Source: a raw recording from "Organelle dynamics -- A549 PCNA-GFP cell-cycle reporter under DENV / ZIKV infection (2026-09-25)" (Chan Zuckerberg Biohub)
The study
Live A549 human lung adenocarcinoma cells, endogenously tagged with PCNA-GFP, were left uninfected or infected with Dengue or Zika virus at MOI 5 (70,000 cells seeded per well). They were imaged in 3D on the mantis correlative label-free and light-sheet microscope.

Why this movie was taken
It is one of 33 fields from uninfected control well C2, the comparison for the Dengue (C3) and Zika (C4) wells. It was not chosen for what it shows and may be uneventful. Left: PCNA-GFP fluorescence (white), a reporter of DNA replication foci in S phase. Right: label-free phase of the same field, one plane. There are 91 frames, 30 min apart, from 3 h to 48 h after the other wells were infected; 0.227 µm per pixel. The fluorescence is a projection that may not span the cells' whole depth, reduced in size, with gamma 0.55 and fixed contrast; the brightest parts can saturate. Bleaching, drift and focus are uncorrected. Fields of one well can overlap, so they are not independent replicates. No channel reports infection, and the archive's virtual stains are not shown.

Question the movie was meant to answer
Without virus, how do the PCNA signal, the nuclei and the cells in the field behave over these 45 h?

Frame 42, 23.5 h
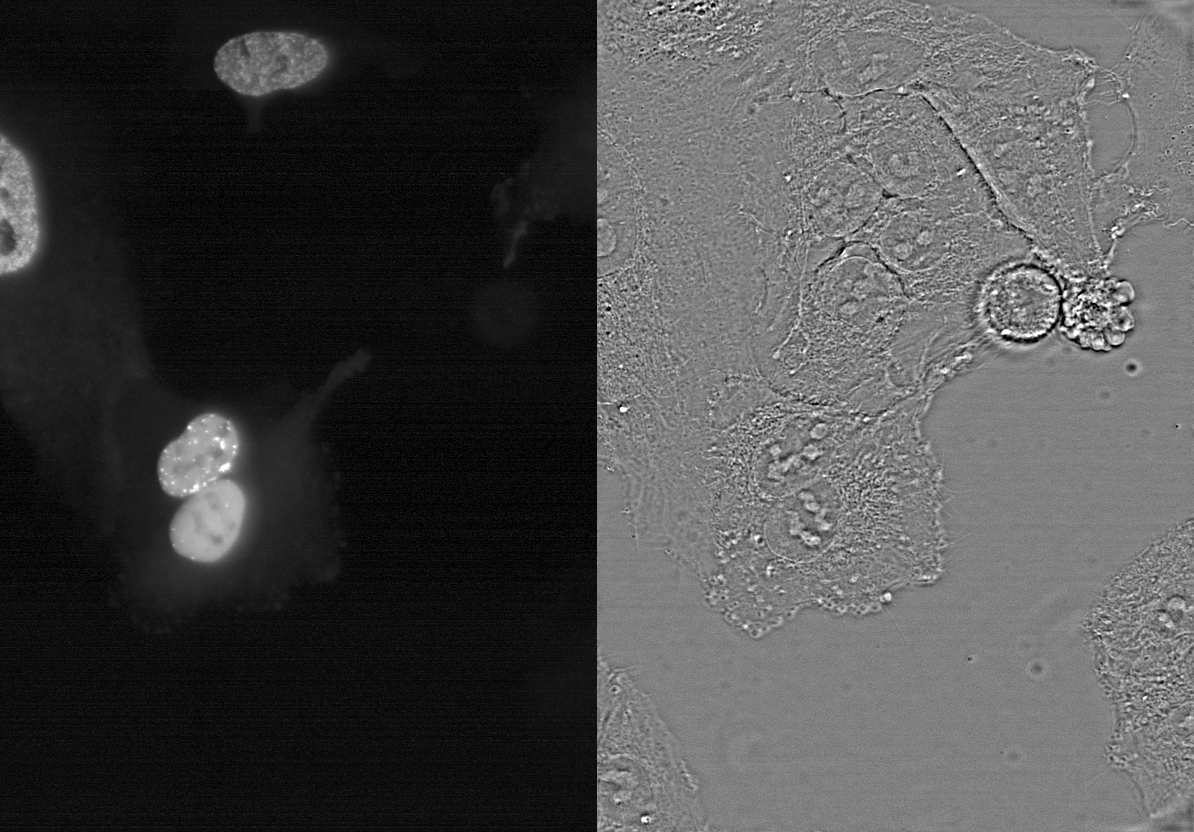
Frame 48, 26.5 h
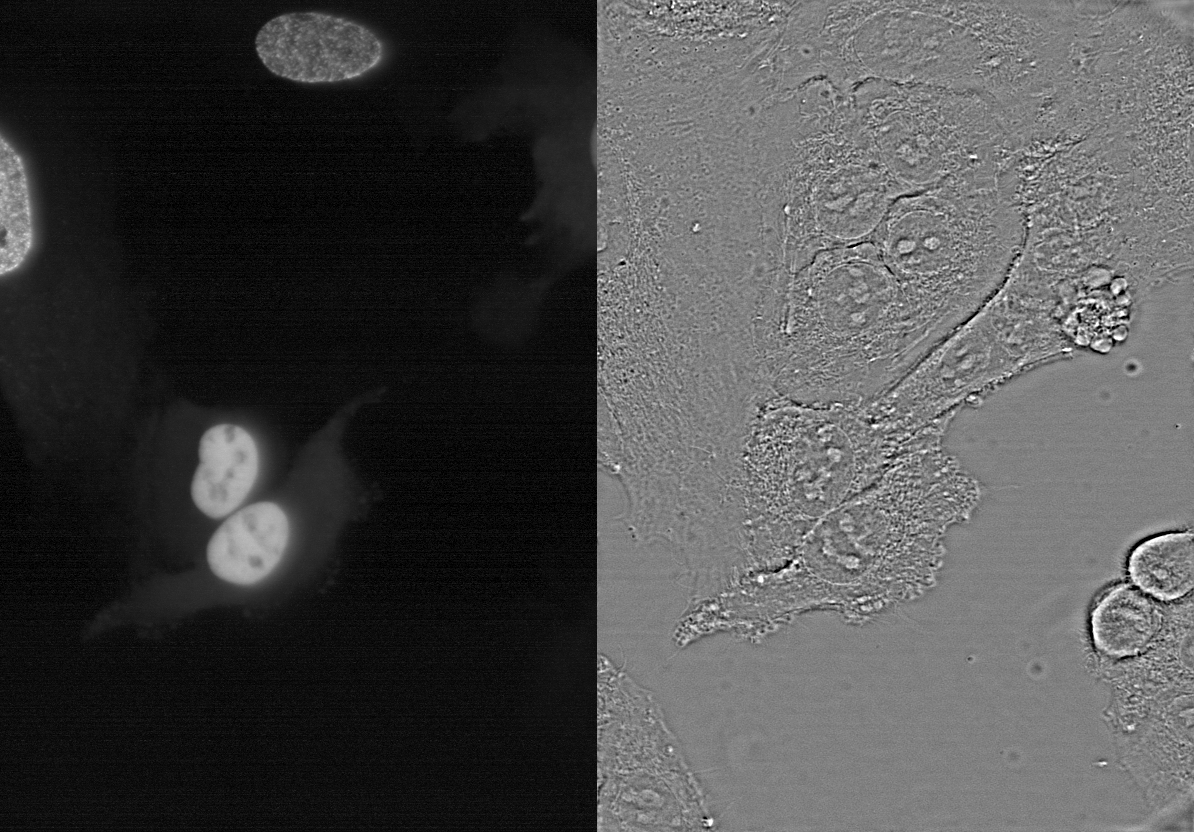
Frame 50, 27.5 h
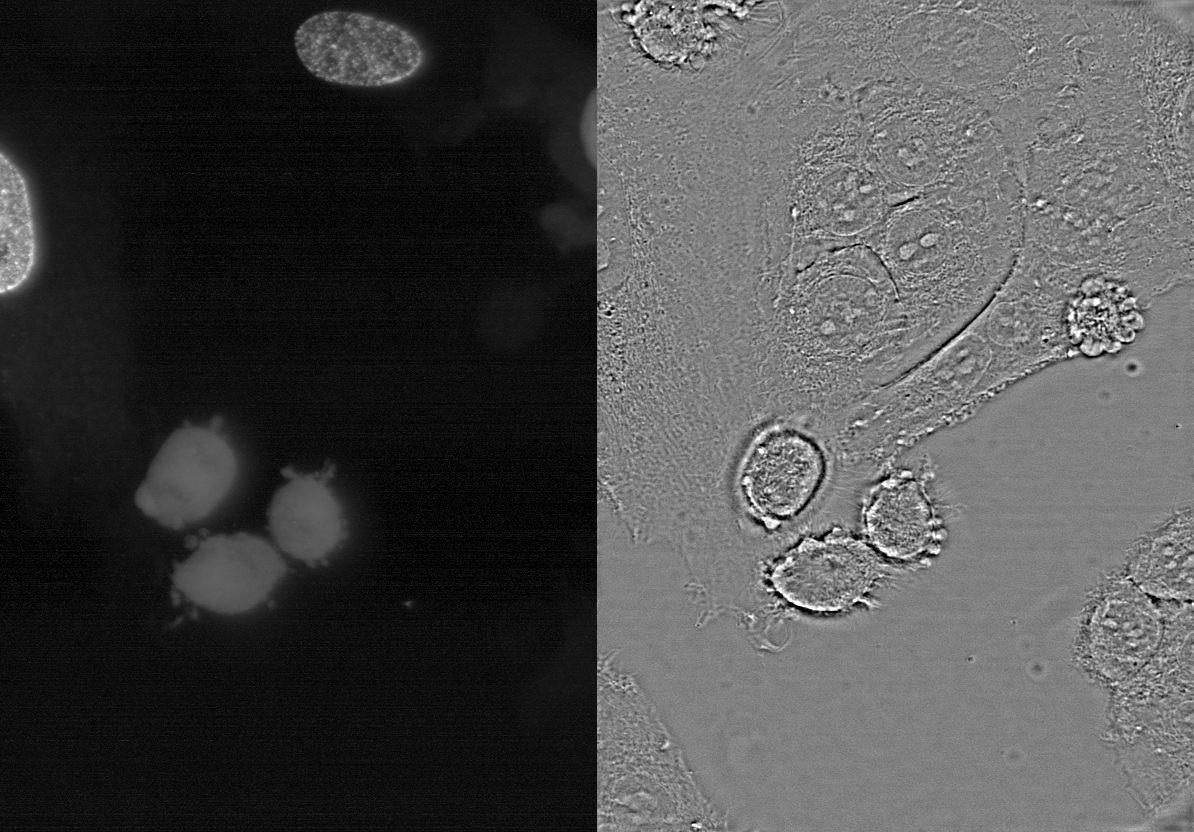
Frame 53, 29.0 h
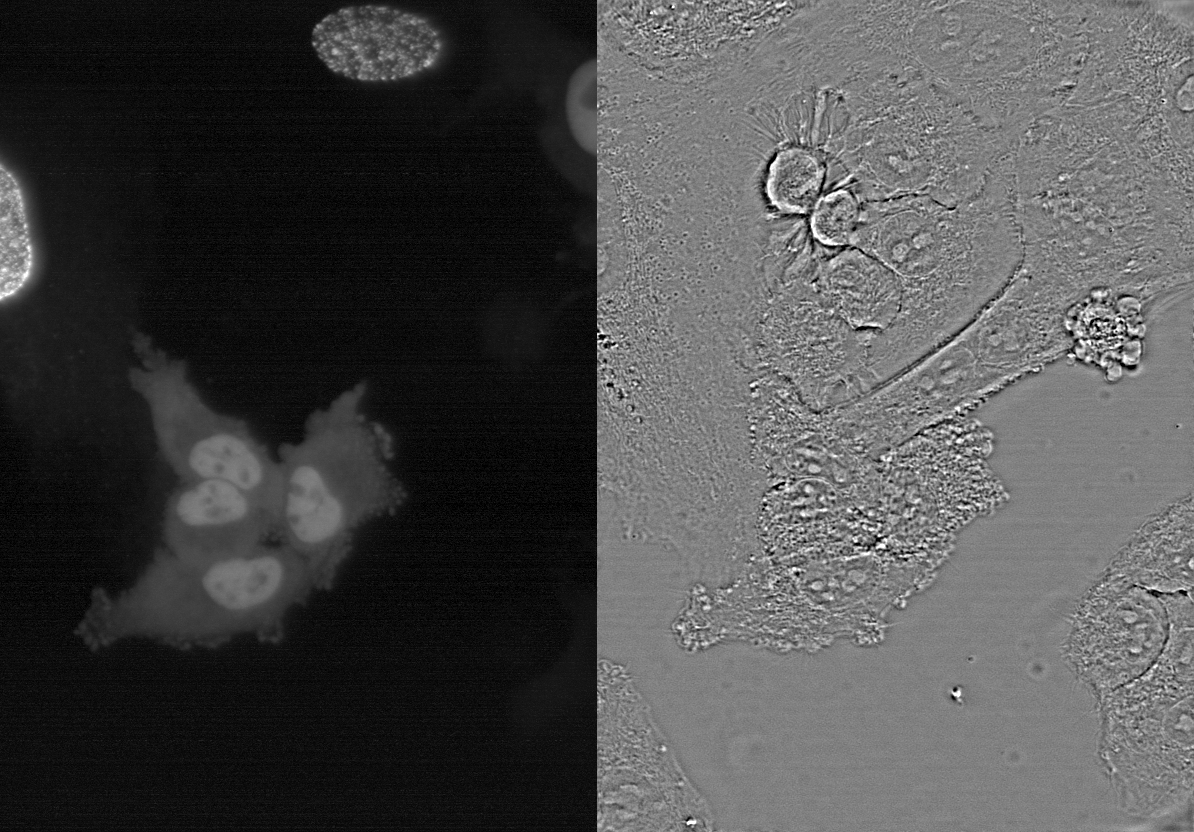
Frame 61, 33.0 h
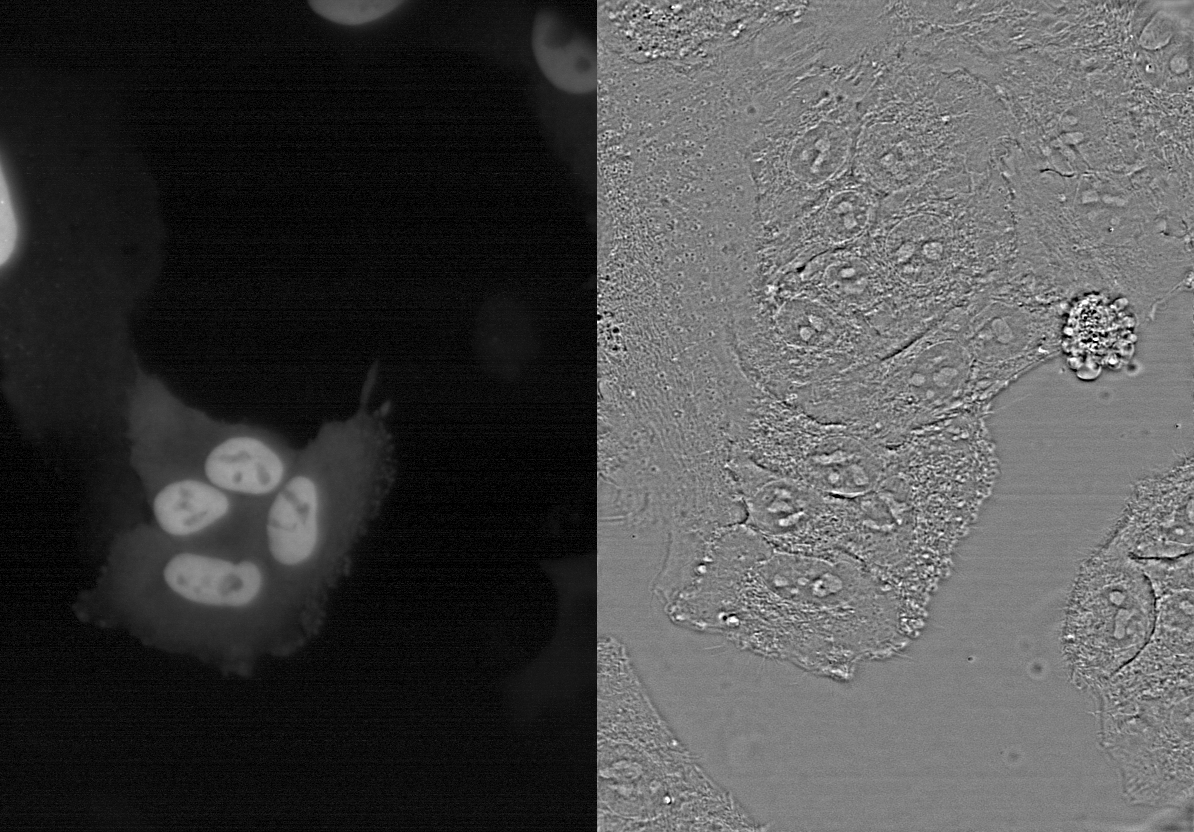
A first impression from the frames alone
Mitoses come in two bursts separated by silent hours, across tagged and apparently untagged cells. Seen: about eight mitotic roundings or cleavages fall between 23.5 and 29 h: several upper-group cells, both bright sisters and two edge cells. About six more fall between about 35.5 and 39.5 h: probably the elongated cell, then upper-group cells, a lower-edge cell, the large edge neighbour and probably a cell at the opposite edge. I noted almost none at 13.5-23 h, 29.5-35 h or 40-48 h. The bursts include lineages that are not obviously related. Inference: seeding, medium change or serum exposure may have partly synchronised the well, or shared conditions may have gated mitotic entry. Small numbers, shared ancestry and missed half-hour mitoses could mimic this. It matters because a change in mitotic rate in a virus well could be a phase shift of such waves.

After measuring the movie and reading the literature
Division bursts here are a small-field coincidence
In one small patch of uninfected lung cancer cells 14 of 19 divisions fell into two clumps with quiet hours between, but in four other patches of the same well only 37 of 149 did, about what chance gives, so we found no sign of a signal timing divisions across the well.

The first reader saw divisions fall into two bursts and suspected that the whole well was partly synchronised. The pattern is there in this field; the explanation is not supported by the other fields.

First, the limits. I examined 5 of 33 control fields and no virus well, scored alone and not blind to time. Cause is untested, since culture history is not recorded. Measured against simple models of dividing families with no synchroniser, the clumping in this field is borderline (p from 0.026 to 0.17, depending on cycle assumptions and one edge event).

Every phase frame was viewed and checked with a rounding detector. Of 19 mitoses, 5 fall at 3.5-13 h, 8 at 23.5-29 h and 6 at 36-39.5 h, with none at 13.5-23, 29.5-35 or 40-48 h. A possible twentieth sits at the bottom edge at 31.5 h. The windows were chosen after seeing the data.

The decisive test is other fields of the same well. Four with no detected overlap gave 149 mitoses. Of these, 81 fall in the main field's silent windows and 37 in its burst windows: 24.8%, against 23.1% expected by chance and 14 of 19 in the main field. Pooled counts fit a flat rate (p=0.75), and a shared wave of half strength would have stood out. Uncurated detections agree, 55 of 214. Two fields do have local clusters inside a burst window, and weak synchrony is only partly excluded. The first reader's refutation criterion, a flat pooled rate, is met on the fields opened.

Lineages suggest how the clumps arose. By eye, the cell dividing at 3.5 h had daughters dividing at 28.5 and 36.5 h; that at 7.5 h, at 29 and 39.5 h; the bright cell at 4 h, at 27 and 27.5 h. So 2 of 3 tracked sister pairs are split between the bursts, which argues against a gate acting on all cells. Automated tracking supports the 36.5 h identity weakly and the 39.5 h one poorly.

Scoring used single-plane phase, so fluorescence projection, bleaching or display scaling cannot have produced the pattern. Viewing one small field could. The nearest work opened tracks A549 lineages with similar sister subtrees; excess synchrony is reported in stromal colonies and suggested in breast cancer cells. Nothing new is established here. About twenty divisions in one field cannot set a baseline for mitotic timing; fields must be pooled before comparing infected wells.

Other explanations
1. Local or clonal coordination in this patch only (about 12%). For: borderline lineage-null p of 0.026-0.17. Against: 2 of 3 tracked sister pairs divide 8 and 10.5 h apart; 0 of 4 other fields is over-dispersed (0.49-0.90), and one field in five at p near 0.03 is unremarkable.
2. Well-wide partial synchrony from seeding, medium or serum (about 4%). For: clumps in one field. Against: 81 of 149 mitoses in the silent windows elsewhere; flat pooled counts. Weak synchrony, well below half strength, is only partly excluded.
3. Shared gating by environment, imaging or a clock (about 3%). Same evidence against.
4. Missed or mis-scored mitoses (about 3%). For: the 31.5 h edge arc; edge cells; 30 min sampling. Against: every phase frame viewed, and the same detector finds many mitoses at these times in the other four fields.

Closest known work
Nearest: PMC6039982 (opened, passages): single A549 cells tracked by time lapse; control doubling time 19 h; subtrees of sisters look alike. Same line and lineage approach; differs in testing a toxin and, in the passages read, makes no claim of division bursts.
PMC13473582 (opened, passages): bone marrow stromal colonies divide more synchronously than a non-interacting branching model. Same kind of test; differs in single-founder colonies of another cell type, where the excess is reported as clear.
PMC13624361 (opened, passages): untreated MDA-MB-468; peaks in lifetime distributions tentatively read as synchronisation; called hypothesis-generating by its authors.
PMC7018508 (opened, passages): sister and cousin cycle lengths correlate.
PMC6299096 (opened, passages): lineage correlations modelled with circadian control, without needing all clocks in phase.
PMC8703172 and PMC7213986 (found, not opened): variable non-cycling or CDK-low periods after mitosis, possible context for unequal sisters.
Left as new: nothing established; only an untested, borderline local clustering in one A549 field.

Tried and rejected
Low-threshold rounding detection fired on ordinary texture, so the threshold was raised and candidates reviewed by eye. Frame contrast and difference drift with confluence and do not count mitoses. In the main field 3 of 23 uncurated candidates fall in silent windows, including debris and the 31.5 h arc. Field 0104 has a cluster at 35-36.5 h that overlaps the main field's second burst, and 0092 has 8 mitoses in the first burst window; these favour a shared wave, but pooled counts are flat. Only counts per field were tested; division rate per cell was not measured. A second zoom on frames 52-76 was not displayed, so late identities rest on a check and the low-scoring tracks of a check. My first branching null was the most favourable to my reading; the rerun was less so and lowered my confidence. Could processing have made it? Scoring used the single-plane phase image, so the fluorescence projection, gamma, bleaching and saturation cannot have; one plane could hide a few roundings. Viewing one small field of the well is the excerpt that makes chance clumps look like waves.

